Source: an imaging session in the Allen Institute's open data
# Interneurons in visual cortex track how long a picture has stood still, and reacted twice as strongly after a mouse quit

A picture that does not move might be expected to leave the visual cortex quieter and quieter. Among the inhibitory neurons of this mouse, once the brief response to a new picture had passed, the opposite was more common. While a striped pattern stood on the screen, 29% of them grew steadily more active over 15 seconds or more, provided she was running, and only 5% faded. Turning the stripes reversed both trends within two seconds.

The session held a second surprise. The mouse became very good at reporting the turns, and the size of the interneurons' response did not change. Then she abruptly stopped working, and the response doubled. These observations come from one hour in one animal.

## The cells and the task

Cortical inhibition comes from several families of interneurons. As established elsewhere, parvalbumin (PV) cells give fast inhibition near the cell bodies of excitatory neurons, and somatostatin (SST) cells inhibit their dendrites. VIP cells mainly inhibit SST cells, which inhibit them in return, and other interneurons occupy layer 1. In this mouse all the families carried the calcium indicator jGCaMP8s, so any family name given to a cell below is a guess from its behaviour.

The recording followed 422 interneurons in primary visual cortex, at eight depths from 40 to 319 µm, about 11 times a second. Activity is given as ΔF/F, the percentage by which a cell's fluorescence exceeds its baseline. Differences are given in points on that scale.

The mouse, a head-fixed 108-day-old female free to run on a disc, was in an early stage of learning to detect visual change. A stationary grating stayed on the screen and now and then turned by 90 degrees, with no blank in between. A lick within one second earned water. There were 248 changes among four gratings: going by their logged angles, a vertical one, a horizontal one, and each of those turned through 180 degrees. Licking too early postponed the next change, and this impatient beginner kept gratings on the screen for 7 to 56 seconds. Her errors made a slow side of the circuit visible.

## A change sets off a fast, ordered volley

Within half a second of a change, 317 cells (75%) became more active, by a median of 12 points. Sham changes, in which the screen stayed the same, did nothing. The volley was broadly tuned: the median responder's preference between vertical and horizontal was 0.13, on a scale where 1 means an exclusive preference. It also grew with depth, averaging 6 points in the four upper planes and 15 in the four lower ones. Another 59 cells were suppressed, 46 of them in the upper planes. That count is less secure, because most of these dips appear only after the glow of surrounding fibres is subtracted.

The cells rose in a consistent order. Among 210 reliable responders, the median cell reached half its peak in about 85 ms, with most between 35 and 155 ms. The absolute times may read a few tens of milliseconds early, but the order repeated on separate halves of the trials (correlation 0.86) and was unrelated to depth. The slowest cells started only about 40 ms after the fastest, and then kept rising for longer. Suppression came last, at about 280 ms. This sequence would be expected if incoming excitation first recruits fast cells of the PV kind, local activity then recruits slower cells, and those in turn inhibit other interneurons.

## Climbing cells and fading cells

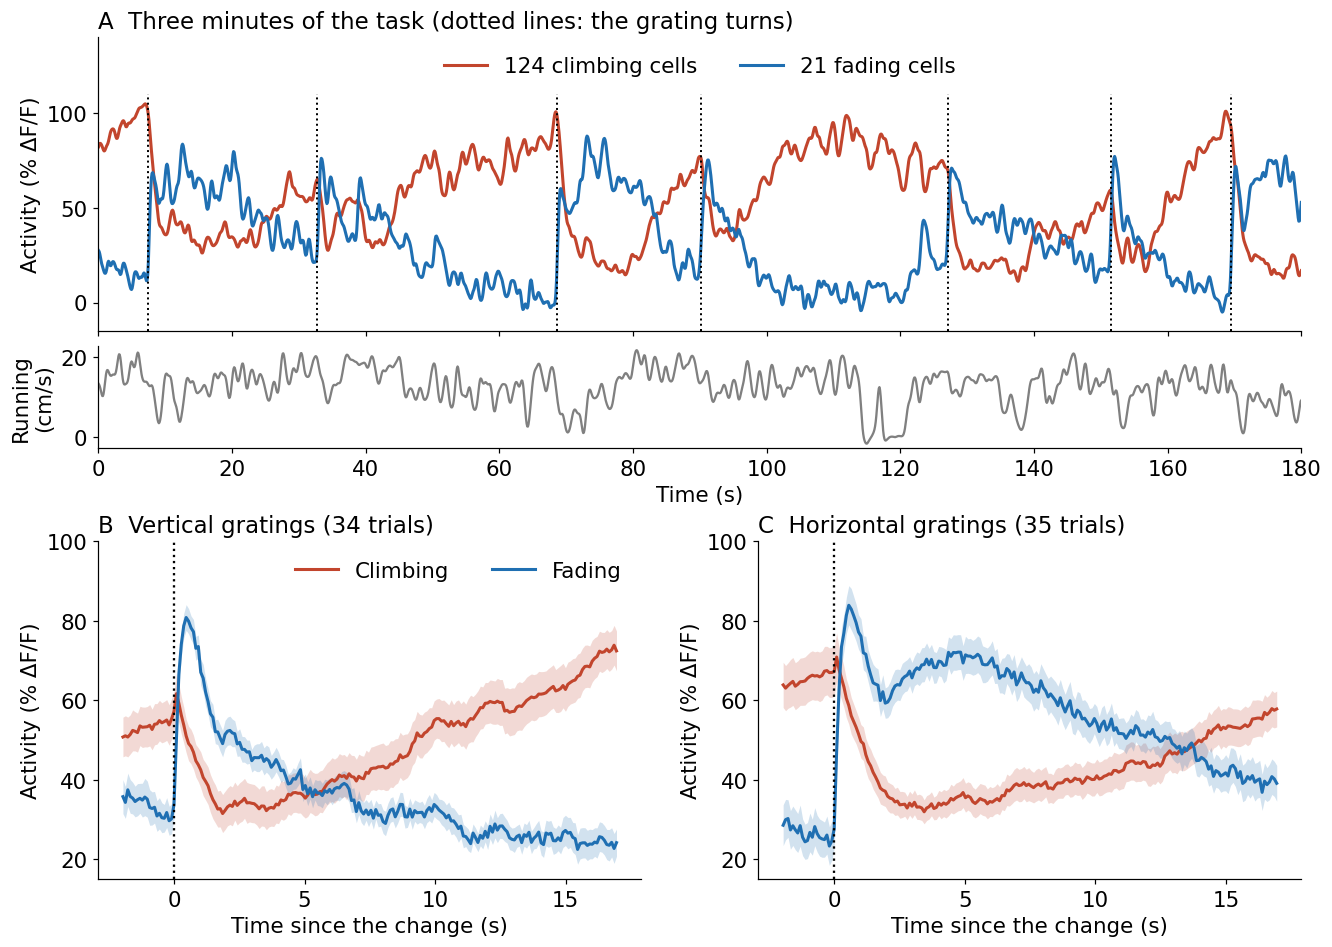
The figure shows two groups of cells over three minutes (A) and averaged over the 69 gratings that lasted more than 17 seconds (B and C; shading is the standard error). Between 3–6 and 14–17 seconds after a change, 124 cells became more active than running and licking could explain. These climbing cells rose on average from 35% to 60% ΔF/F. Over the same interval, 21 fading cells fell from 56% to 33%. Both effects kept most of their size on trials that played no part in choosing the cells. The groups are the two ends of a continuum, and climbers were found at every depth.

A cell's first half second predicted its slow course. The median fader gave a large volley, 25 points, and gave it late, reaching half its peak at about 140 ms against 80 ms for other responders. The median climber gave only 2 points. Across all cells, a larger volley went with less climbing (rank correlation −0.45).

The climb was more than recovery from drinking. Climbers gained 27 points after rewarded changes, 22 after unrewarded ones and 29 during uninterrupted running. They still gained 12 points when the mouse was slowing down, so speed contributes but does not account for it. When she stood still, however, they stayed near 10% ΔF/F whatever the grating's age. The climb was not borrowed from surrounding fibres: cell bodies brightened by 10% and their surroundings by 4%.

The next change reset the climbers. After a long wait during running, they lost 36 points within a few seconds, and they lost 30 when no reward followed. A sham change, or a similar slowing of the mouse without a change, lowered them by about 1 point.

Other work suggests who these cells are. During a sustained drifting grating, SST cells mostly weaken while VIP and PV cells strengthen (Heintz and colleagues, 2022). VIP cells favour low contrast and are suppressed by high contrast, the reverse of SST cells (Millman and colleagues, 2020). The faders may therefore be SST-like, and the climbers a mixture that includes VIP cells. As the visual pathway adapts, a stationary grating would come to act like a faint one and release the cells that running drives and strong contrast holds down. One event fits this well. When the task ended and the grating presumably vanished, the climbers leapt from 114% to 178% ΔF/F, their highest level of the hour, even though the mouse slowed.

The simplest wiring, in which faders directly hold climbers down, remains possible. The two groups were anticorrelated during running (−0.42), and stayed so (about −0.4) once the grating, its age, behaviour and slow drift were allowed for. But this appears only after the surrounding glow is subtracted, and both groups may simply follow the same adapting input. A rising expectation of reward is also not excluded. Nearly all long gratings were prolonged by premature licks, and after the mouse quit, the climb during running slowed from about 3 points a second to 1, though from a higher start.

## Horizontal stripes give the faders a second wave

The faders gave the same initial volley to vertical and horizontal gratings, a mean of 37 to 38 points, and under both they then dropped steeply until about two seconds. There the courses parted. Under vertical stripes they were halfway back by 1.4 seconds and went on falling. Under horizontal ones they rebounded to a second crest at about five seconds, some 30 points above the vertical level, and took about 10 seconds to fall halfway back. The climbers mirrored this. At 7 to 12 seconds they stood 16 points lower under horizontal stripes, with behaviour allowed for.

The second wave belonged mostly to one of the two horizontal gratings. Over all changes, long and short, that grating held the faders about 25 points above the vertical level, and its half-turned copy only about 10. The particular pattern, and not orientation alone, therefore set how long the response lasted. Eye movements are an unlikely cause. Head-fixed mice move their eyes almost entirely sideways (King and colleagues, 2023), which should refresh vertical stripes on the retina and make those last longer. A better guess is that the excitatory neurons feeding this patch of cortex sustain their firing longer for that pattern. With only 21 faders in one patch, the bias could be local.

## Seconds later, the cells still tell which grating is there

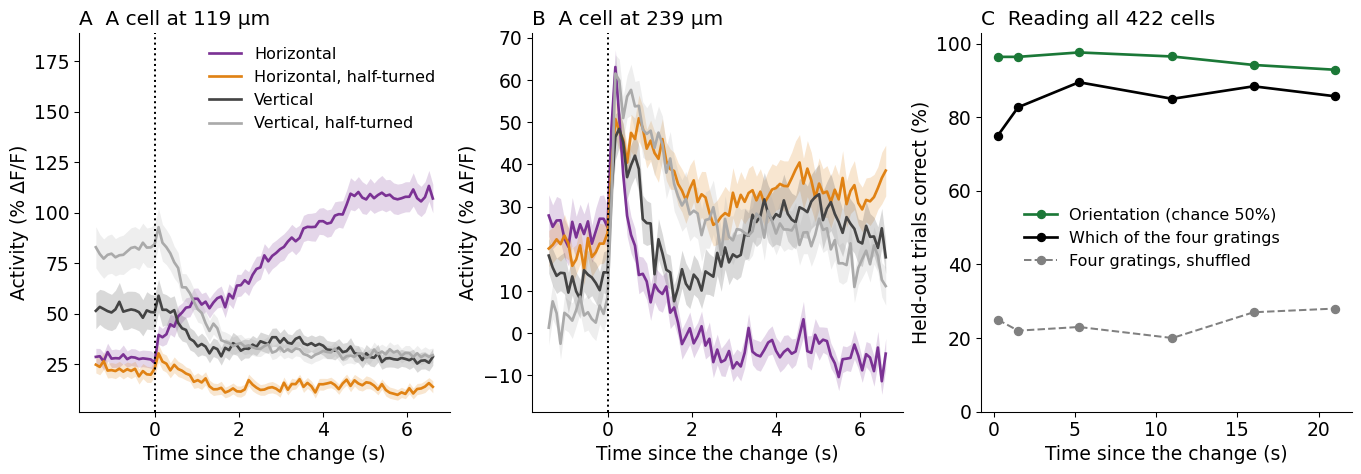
The brief volley was broadly similar for all four gratings, but the activity that followed was more selective. In the first half second, 131 cells distinguished vertical from horizontal. At 4 to 6.5 seconds, 249 did.

More unexpectedly, 252 cells (60%) distinguished the horizontal grating from its own half-turned copy, against 75 during the volley. The figure shows the two clearest cases, which have opposite preferences (A and B). Most of these cells, 182, favoured the same copy. Another comparison, between the two vertical gratings, separated only 110 cells, and these split evenly. The horizontal preferences were stable between the two halves of the session (correlation 0.77) and were present before any background was subtracted.

Together the cells identified which of the four gratings was showing on 75% of held-out trials during the volley, on 90% at about five seconds, and on 86% after twenty seconds (C). Chance is 25%, and running and licking did no better than chance. Orientation alone was read correctly on at least 93% of trials throughout.

Half a turn leaves a grating's orientation unchanged but can move its light and dark bars. The probable explanation is that the interneurons are sensitive to which bar lies over their part of the visual field. Neighbouring cells look at nearly the same place, which would explain the shared preference. Sideways eye movements would blur the position of vertical bars while sparing horizontal ones. Neither the displayed images nor the eyes could be checked, so this remains an inference. Either way, the interneurons' activity was specific to the picture long after it appeared.

## The volley doubles when the mouse quits

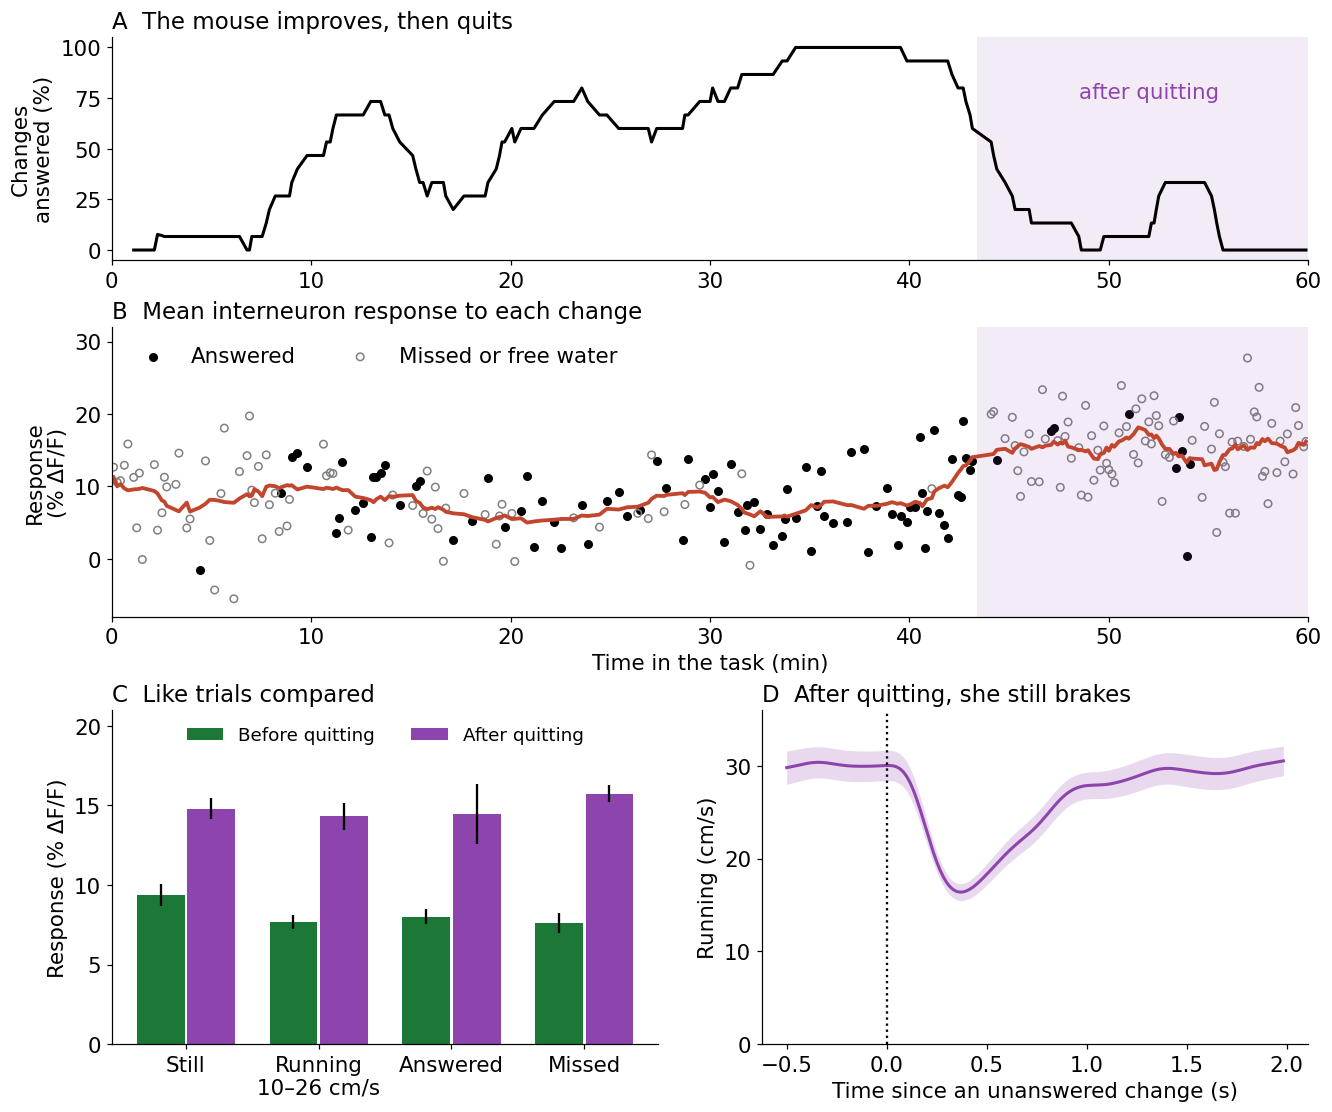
The hour fell into three parts (A). In the first 30 minutes the mouse answered 38 of 98 changes, not counting those that came with free water. From minute 30 to minute 43 she answered 50 of 53, with a median delay of 0.61 seconds. Her random licking would have scored about 25% in either period. Then, having drunk about 0.9 ml, she quit, and answered only 9 of the last 84.

The improvement left the size of the volley untouched. Averaged over all cells, it was 8.1 points in the poor period and 8.0 in the good one. Within the poor period it was the same for answered and missed changes (a difference of 0.5 ± 1.0 points). After she quit, it was 15.5 points (B). The rise was a step, best placed at minute 42.7 (95% interval 41.9 to 44.2), within a minute of the end of her run of correct answers. The data cannot say which came first.

The step survived comparison of like trials (C). With the mouse standing still, the volley grew from 9.4 to 14.8 points, and at matched running speeds from 7.7 to 14.3. It was large even on the nine changes she still answered, so it belonged to her lasting state and not to the single decision. The first 100 ms were unchanged, and the extra activity came in the next 100, ahead of her usual lick. It appeared at all eight depths, and the focus drifted by less than 1 µm. With speed, waiting time and starting activity allowed for, about 230 cells responded more and 9 responded less.

The increase looked more like an addition than an amplification. Across cells, the late response was about 1.16 times the earlier one, plus 6 points. The faders, already strongly driven, went only from 36 to 41 points. The climbers, which as a group had barely joined the volley, went from 1 to 9. The shift was not confined to the volley: at similar running speeds, the cells' overall activity rose from 48% to 72% ΔF/F.

The mouse does not seem to have become drowsy, and had not stopped seeing. She ran faster after quitting, 19 cm/s on average against 15 in her good period, although she also stood still for 28% of the time against 4%. When running, she braked for changes that she no longer answered, from 30 to 18 cm/s on average, slowing on 41 of 48 such occasions (D). Visual information still reached her legs when it no longer moved her tongue.

Mice are known to disengage at high arousal as well as low (Hulsey and colleagues, 2024). A plausible guess is that this one became sated and restless, and that a shift in neuromodulation let visual input recruit interneurons that it had previously left near threshold. A wider pupil admitting more light could also contribute. Because she quit only once, the link to quitting rests on a single coincidence in time. Stronger interneuron responses also need not mean a more inhibited cortex, since they may reflect stronger excitation.

## Volleys with nothing on the screen to cause them

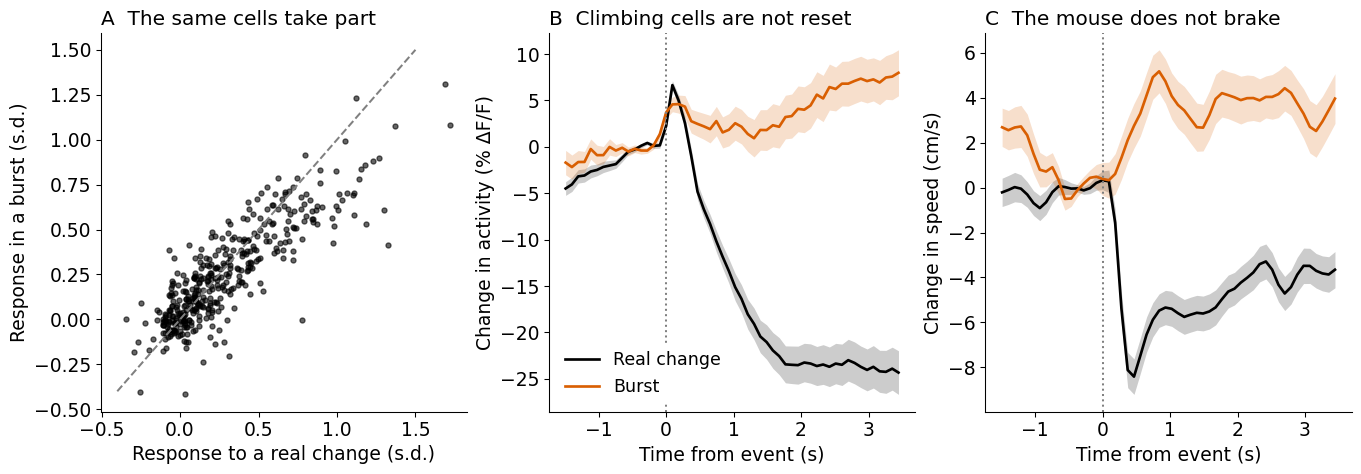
About four times a minute, 140 times in 33 minutes of waiting, the faders jumped together while the grating stood still. The other 401 interneurons, which played no part in finding these moments, joined in much as they did for a real change. For the 68 bursts during continuous running, the pattern across cells matched the real volley with a correlation of 0.86 and reached about two-thirds of its size (A). Ordinary accelerations of the mouse produced no such pattern, but the faders' small everyday fluctuations did (correlation 0.8). The bursts are thus the largest swings of cells that habitually rise and fall together.

Yet the bursts lacked the consequences of a change. The climbers went on rising by a few points, as they did at other moments, whereas real changes during running cost them 21 on average (B). The mouse sped up slightly instead of braking (C). While she was working, a lick followed 47% of bursts, against 43% of other moments in the wait and about 60% of real changes.

Eye movements or blinks could cause the bursts by briefly refreshing the retinal image, but so could fluctuations arising within the brain. Either way, the volley's pattern probably reflects which cells share an input, and does not by itself mark a new picture. A brief surge in the faders did not reset the climbers. It was over within two seconds, however, so their larger and longer response to a real change still might.

## Running sets the level, and almost no cell is silent

The mouse ran for 81% of the task, and running moved the population more than the average change did. Mean activity was 10% ΔF/F at rest and 52% during running, with 358 cells rising and only 10 falling. Climbers gained 58 points and faders 21. Running is well known to excite cortical interneurons, and arousal cannot be separated from it here.

Reward had no comparable effect. While the mouse was still working, and with running allowed for, 87 cells were less active one to two and a half seconds after rewarded changes than after unrewarded ones. Another 73 were more active, leaving the average almost unchanged. All of these effects could equally be attributed to licking. A reward response like that reported for VIP cells in an auditory task (Szadai and colleagues, 2022) could therefore be neither confirmed nor excluded.

Activity was dense and graded. Only eight cells had strongly skewed activity, the mark of a quiet baseline broken by rare large events. Single volleys were nonetheless partial. On a typical change, 18% of cells rose by more than their own ordinary fluctuations, against 5% by chance, and only six cells did so on more than four changes in five. Forty-six cells had no average volley, but most of those showed a slow trend or a grating preference. No more than five of the 422 were unrelated to the gratings on every measure. Cells that never lit up may have escaped detection, but among the visible ones, apparent indifference to the picture mostly came from looking only at its first half second.

